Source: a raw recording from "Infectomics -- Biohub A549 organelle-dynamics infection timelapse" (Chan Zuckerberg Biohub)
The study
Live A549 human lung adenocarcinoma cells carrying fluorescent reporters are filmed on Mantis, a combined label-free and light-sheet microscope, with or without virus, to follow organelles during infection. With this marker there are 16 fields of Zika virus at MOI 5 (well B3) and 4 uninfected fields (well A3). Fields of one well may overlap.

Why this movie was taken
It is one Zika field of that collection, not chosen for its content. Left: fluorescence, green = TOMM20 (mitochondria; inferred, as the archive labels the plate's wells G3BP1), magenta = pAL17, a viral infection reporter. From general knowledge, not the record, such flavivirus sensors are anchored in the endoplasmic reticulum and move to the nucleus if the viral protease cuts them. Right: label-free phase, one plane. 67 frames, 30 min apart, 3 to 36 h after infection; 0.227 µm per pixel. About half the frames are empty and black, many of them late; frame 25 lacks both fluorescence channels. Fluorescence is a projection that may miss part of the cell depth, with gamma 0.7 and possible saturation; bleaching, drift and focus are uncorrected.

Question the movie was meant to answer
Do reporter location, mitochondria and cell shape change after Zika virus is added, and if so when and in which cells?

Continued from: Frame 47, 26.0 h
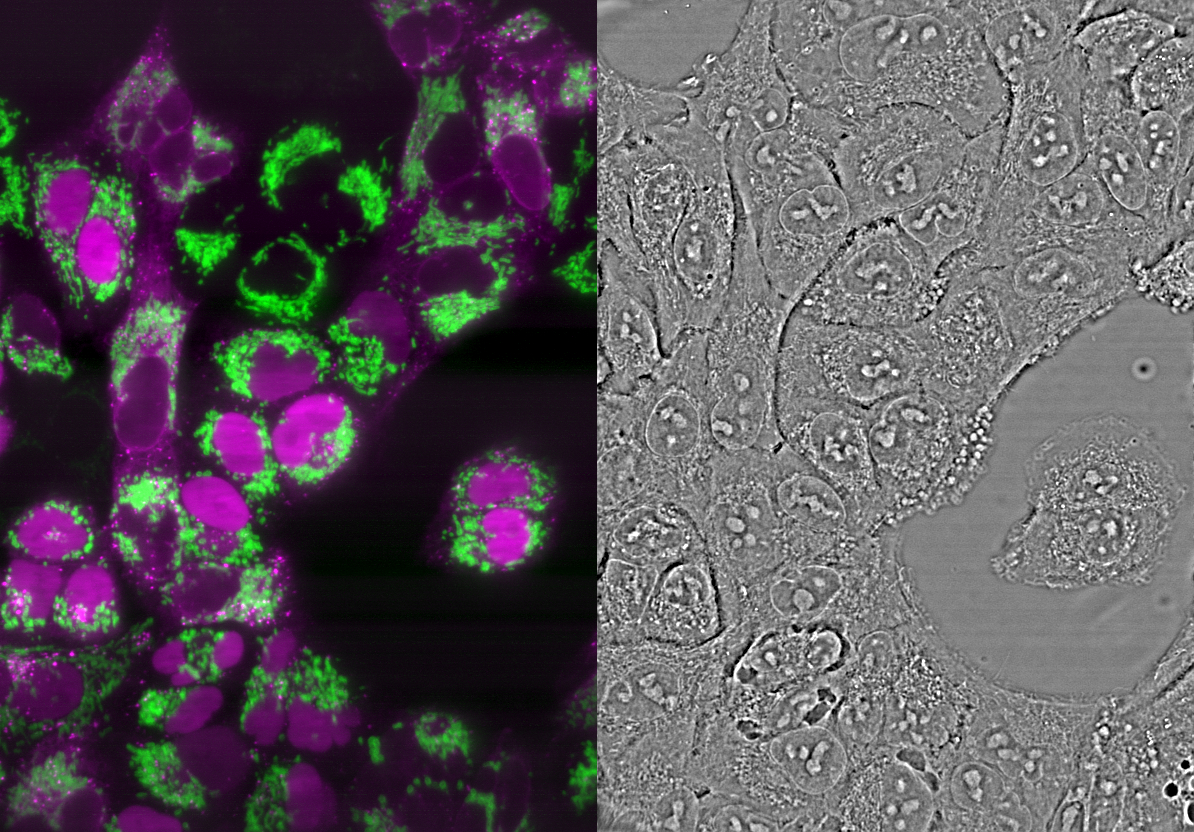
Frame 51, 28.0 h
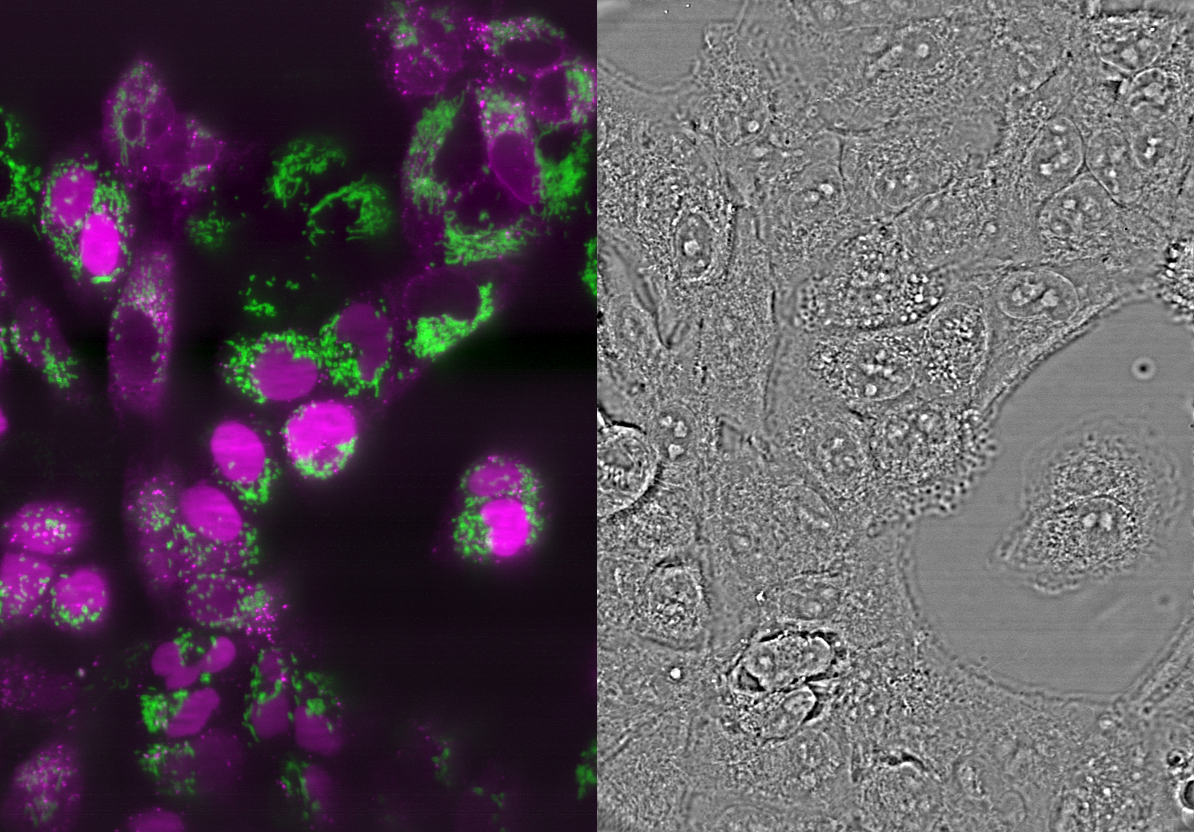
The cells that already hold nuclear reporter keep it, but the elongated cell does not convert. The heart-shaped nucleus stays filled throughout, which strengthens the case for protease release there, while the elongated cell still has a dim nucleus with a reporter rim through 27.0 h. Infection, or the sensor's response to it, therefore still looks uneven among neighbours.

The retracted cells below the central cluster stay pulled in for two more hours without rounding fully, dividing or clearly breaking up. That argues further against mitosis and fits a slow loss of adhesion, possibly virus-related. By 27.0 h small clefts also open between cells in the central cluster, perhaps from weakening contacts or contraction. An unlabelled cell at the left edge rounds up between 27.0 and 28.0 h, probably entering mitosis.

TOMM20 changes little until 27.0 h, then fades in flat cells, including reporter-poor ones, as phase blurs; a higher focal plane explains this better than mitochondrial loss. It may also exaggerate the two-lobed cell's compact shape and the granules over neighbouring cells.

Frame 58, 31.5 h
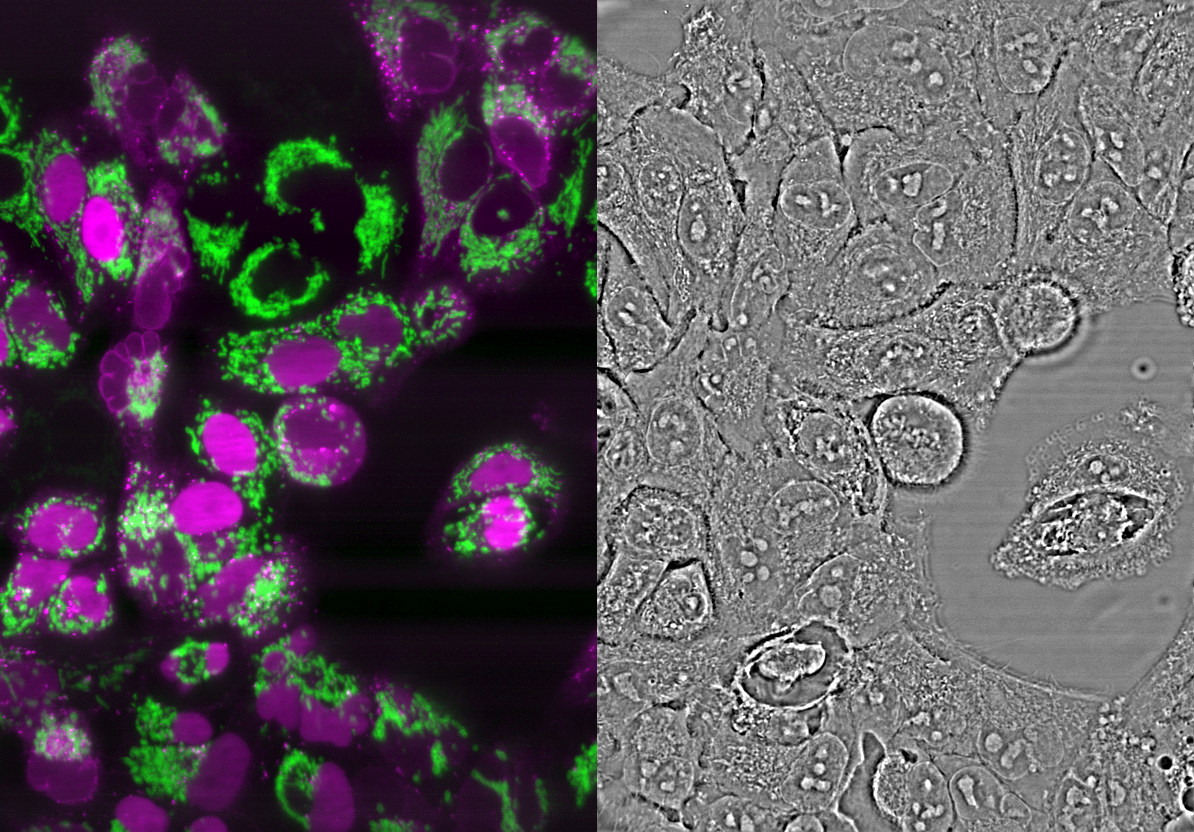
Two divergent mitoses now separate free from membrane-bound reporter. The elongated cell, still holding a dim, rimmed nucleus at 28.0 h, is replaced by two compact bodies at 29.0 h. At 31.5 h these daughters have spread with reporter tracing their nuclear envelopes but no bright filling. Its reporter therefore stays largely anchored even through division, showing no sign of cleavage. The lower daughter's nucleus is petal-shaped around clustered mitochondria, like the earlier lobed daughters. Faulty segregation or envelope reassembly is likely, perhaps from reporter overexpression; nothing ties it to virus.

The two-lobed cell kept filled nuclei at 29.0 h, but by 31.5 h is a smooth sphere about 21 µm across, with reporter dispersed throughout and coarse, chromosome-like granules at its centre. Envelope breakdown at mitosis best explains this and indicates soluble reporter, consistent with earlier cleavage; death remains possible. A neighbouring reporter-poor cell also rounds.

Injury spreads among nuclear-positive cells. The ring-enclosed cell, flat at 29.0 h, begins to pull in, with dark gaps and coarse granules around a nucleus that is still filled. This is some 13 h after its nuclear reporter rose. Below the central cluster, a nuclear-positive cell shrinks inside a widening gap, and the lower of the isolated pair contracts within dark spaces. Mitochondria are dense again elsewhere, confirming that their fading was focal.

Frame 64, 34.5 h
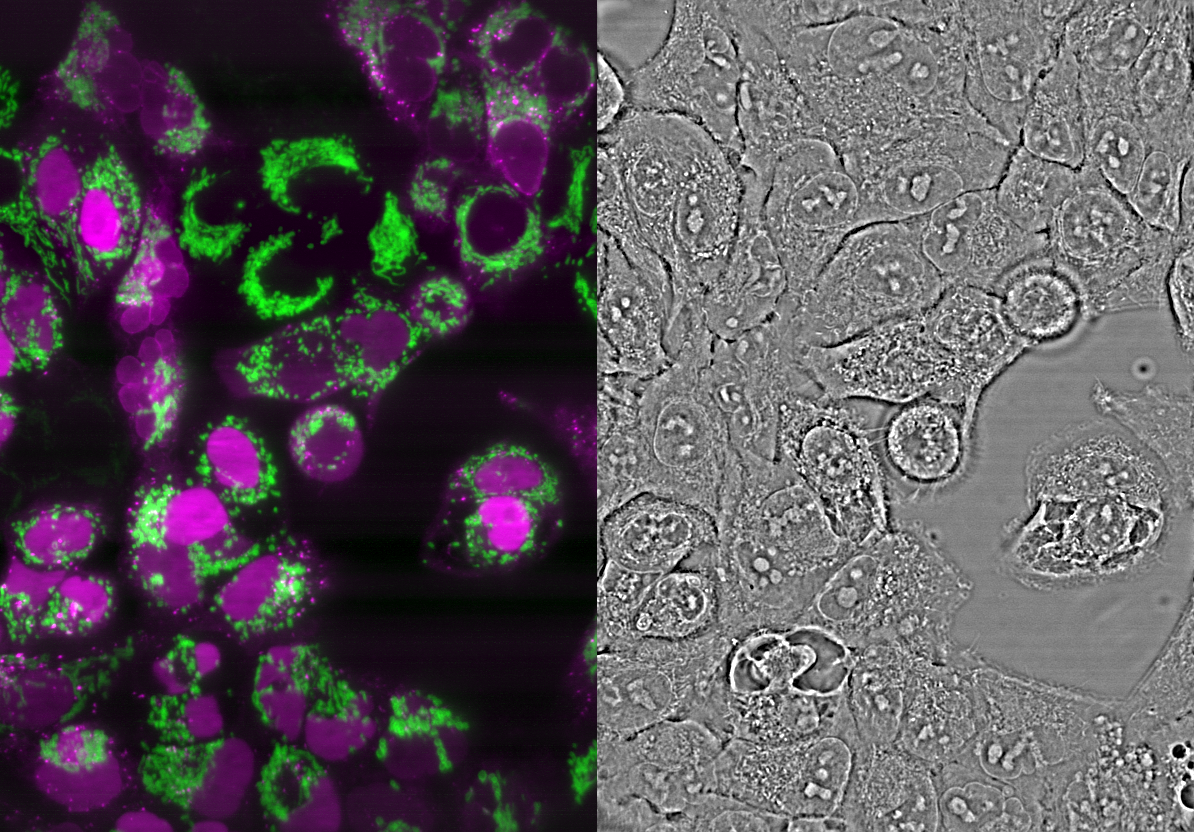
The cell with the heart-shaped nucleus loses its nuclear reporter. At 31.5 h its nucleus was about seven times brighter than the cytoplasm; at 34.5 h the two are nearly equal, as nuclear signal has fallen and cytoplasmic signal has risen. Phase shows granules in place of the clear nucleus, the cell is pulling in, and its mitochondria are short and separate. Mitotic envelope breakdown or a failing nuclear barrier could explain this. Its neighbour, with a dimmer, bean-shaped nucleus, keeps its reporter inside.

Rounding now lasts longer than in most earlier mitoses, which finished within two hours. The reporter-filled sphere from the two-lobed cell is still round after three hours, with its reporter dispersed, but is about 17 µm across, roughly half its former volume. That fits one slow daughter whose sister I cannot find, or shrinkage of an arrested or dying cell. Its reporter-poor neighbour is also round, and may be delayed in mitosis; no frames show the hours between.

The ring-enclosed cell is now strongly contracted, hung from its neighbours with gaps and granules around a filled nucleus. Cells below the central cluster and in the isolated pair stay contracted with filled nuclei, fitting progressive injury. The elongated cell's upper daughter now has several nuclear lobes like its sister, without strong filling. Reporter-poor cells stay spread with dense mitochondria, though their infection status is unreadable.

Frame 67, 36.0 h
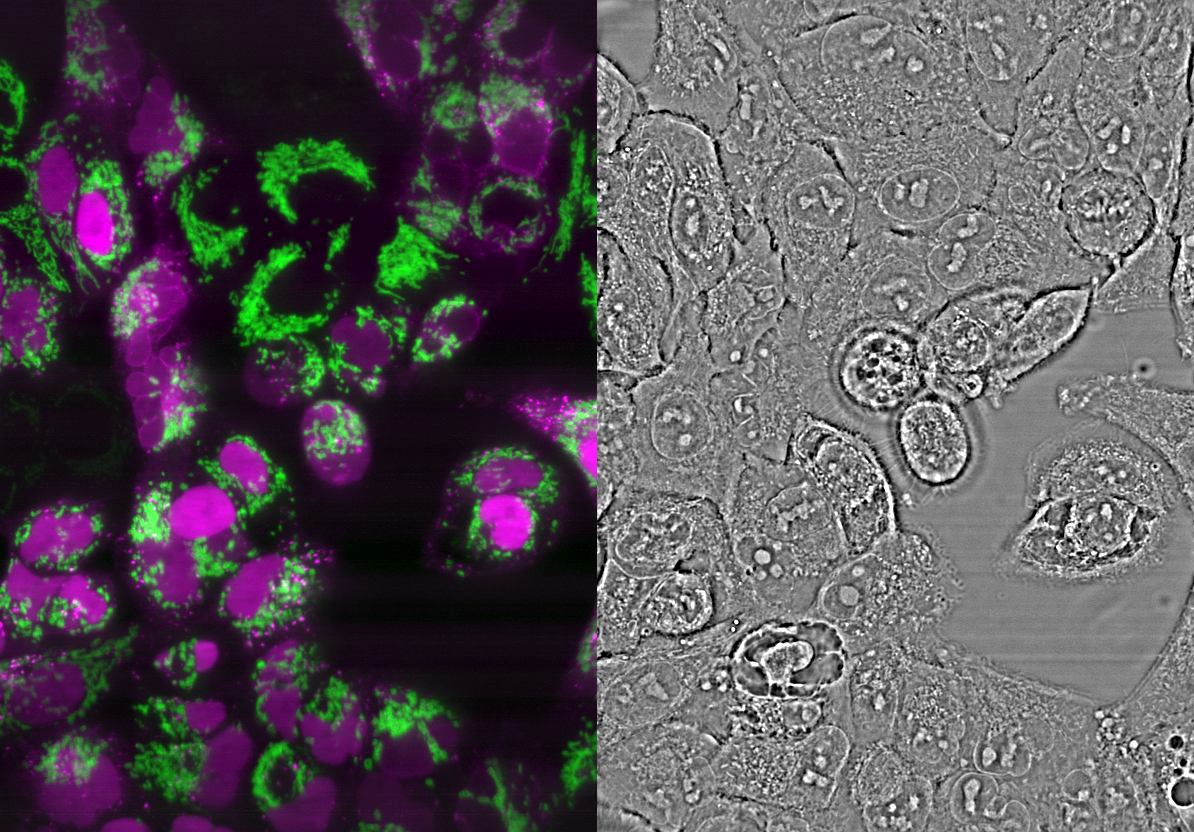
The cell with the heart-shaped nucleus, whose nuclear reporter had leaked out by 34.5 h, rounds up by 35.5 h. Its reporter is evenly diffuse, its mitochondria are pushed aside, and coarse dark spaces fill its interior in phase. No chromosome plate is visible, so injury with vacuolation now seems likelier than mitosis, though it could be an abnormal division. Zika causes ER-derived vacuolation and paraptosis-like death in other human cells [PMC6971992]. The neighbour with the bean-shaped nucleus contracts alongside but keeps its nuclear reporter. The ring-enclosed cell shrinks too: its nucleus, about 120 µm² at 34.5 h, is near 85 µm² and dimmer.

The reporter-poor round cell has probably divided late: an elongated, nucleated cell and a second compact body now lie at its site, both with mitochondria. The reporter-filled sphere becomes oval but has not flattened, so its fate stays open. Near the upper right, a dark-nucleus cell ringed by mitochondria enters mitosis, with a chromosome plate at 35.5 and 36.0 h.

Nuclear reporter does not by itself mean collapse. At the right edge a cell with a brightly filled nucleus extends into the gap, and in the left island the brightest of the two filled nuclei belongs to a spread cell beside threadlike mitochondria. Most flat cells keep networked mitochondria, so damage remains uneven at 36 h. Uninfected fields show no comparable nuclear filling by this time, which links the reporter change to infection more firmly than the injury.

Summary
A549 cells carry TOMM20-labelled mitochondria and a reporter that, in sensors of this type, is held at the ER until viral protease frees it to enter the nucleus. From 3 to about 14.5 h, most reporter-bearing cells keep darker nuclei and repeatedly divide; apparent nuclear filling mostly follows focus or recent mitosis. Between 12.5 and 15.5 h reporter starts to rise in both nuclei of the isolated pair. By 18.5 h it also rises, without division, in the central cluster's ring-enclosed nucleus and in two cells of the left island, and from about 23.5 h in the heart-shaped nucleus. The elongated cell stays dim and rimmed, and its daughters at 31.5 h still show reporter on their nuclear envelopes. The two-lobed cell rounds by 31.5 h and its reporter disperses, as expected if soluble. From 24.5 h some nuclear-positive cells retract; the ring-enclosed cell follows from 31.5 h. The heart-shaped nucleus loses its reporter by 34.5 h, and that cell is round and apparently vacuolated by 35.5 h. Mitoses continue to 36 h, and most spread cells keep networked mitochondria.

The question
Largely yes for the reporter, in part for shape, and not in general for mitochondria. Reporter moves into individual nuclei, from 12.5 to 15.5 h in the first cells and up to about 10 h later in others. The isolated pair's nuclei, no brighter than their cytoplasm until 12.5 h, double by 18.5 h. In three uninfected fields nuclei do not fill and reporter weakens to 36 h, while a second Zika field also gains filled nuclei. Asynchronous Zika protease activity is therefore the likeliest cause, and leakage or focus alone a poor one, though each condition is one well and cleavage is not seen directly. Shape changes follow in some positive cells, about 13 h after the rise in the ring-enclosed cell, but others stay spread, including two left-island cells, one with among the brightest nuclei. Mitochondria show no general, lasting change; field-wide thinning follows focus, although some failing cells have short or displaced mitochondria. Infection in reporter-poor cells is unreadable, and missing frames blur the timing.

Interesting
First, daughters of several mitoses have lobed or multiple nuclear compartments, at 5 h, before much reporter release, and later both with filled nuclei (21 h) and with dim ones (26 and 36 h). Reporter-lined, divided-looking nuclei also occur in uninfected fields, so virus is not needed. Tethering membranes to chromosomes before mitosis gives multilobed nuclei in other cells [PMC9066052]; excess ER-anchored reporter might act similarly. I am fairly sure of the shape, not the cause. Label chromatin and lamin, and vary reporter level.

Second, nuclear-positive neighbours have different fates: in the isolated pair, the brighter lower cell contracts from 31.5 h while its partner stays more spread, yet an equally bright left-island cell stays flat. Viral load or host response may differ. The contrast is clear, its cause a guess. Track reporter onset per cell, then stain for viral RNA and interferon-response proteins.

Third, the heart-shaped nucleus gains reporter over hours, then loses it to the cytoplasm before the cell rounds and fills with coarse spaces. A failing nuclear barrier in a dying cell, or an abnormal mitosis, could do this; Zika causes paraptosis-like vacuolation in other human cells [PMC6971992]. Shrunken cells elsewhere lie in ring-shaped spaces crossed by strands, probably retraction. Confidence is low, because some spread, uninfected cells also hold coarse dark vesicles. Use a nuclear-integrity marker, ER and lysosome markers, and three-dimensional membrane imaging.

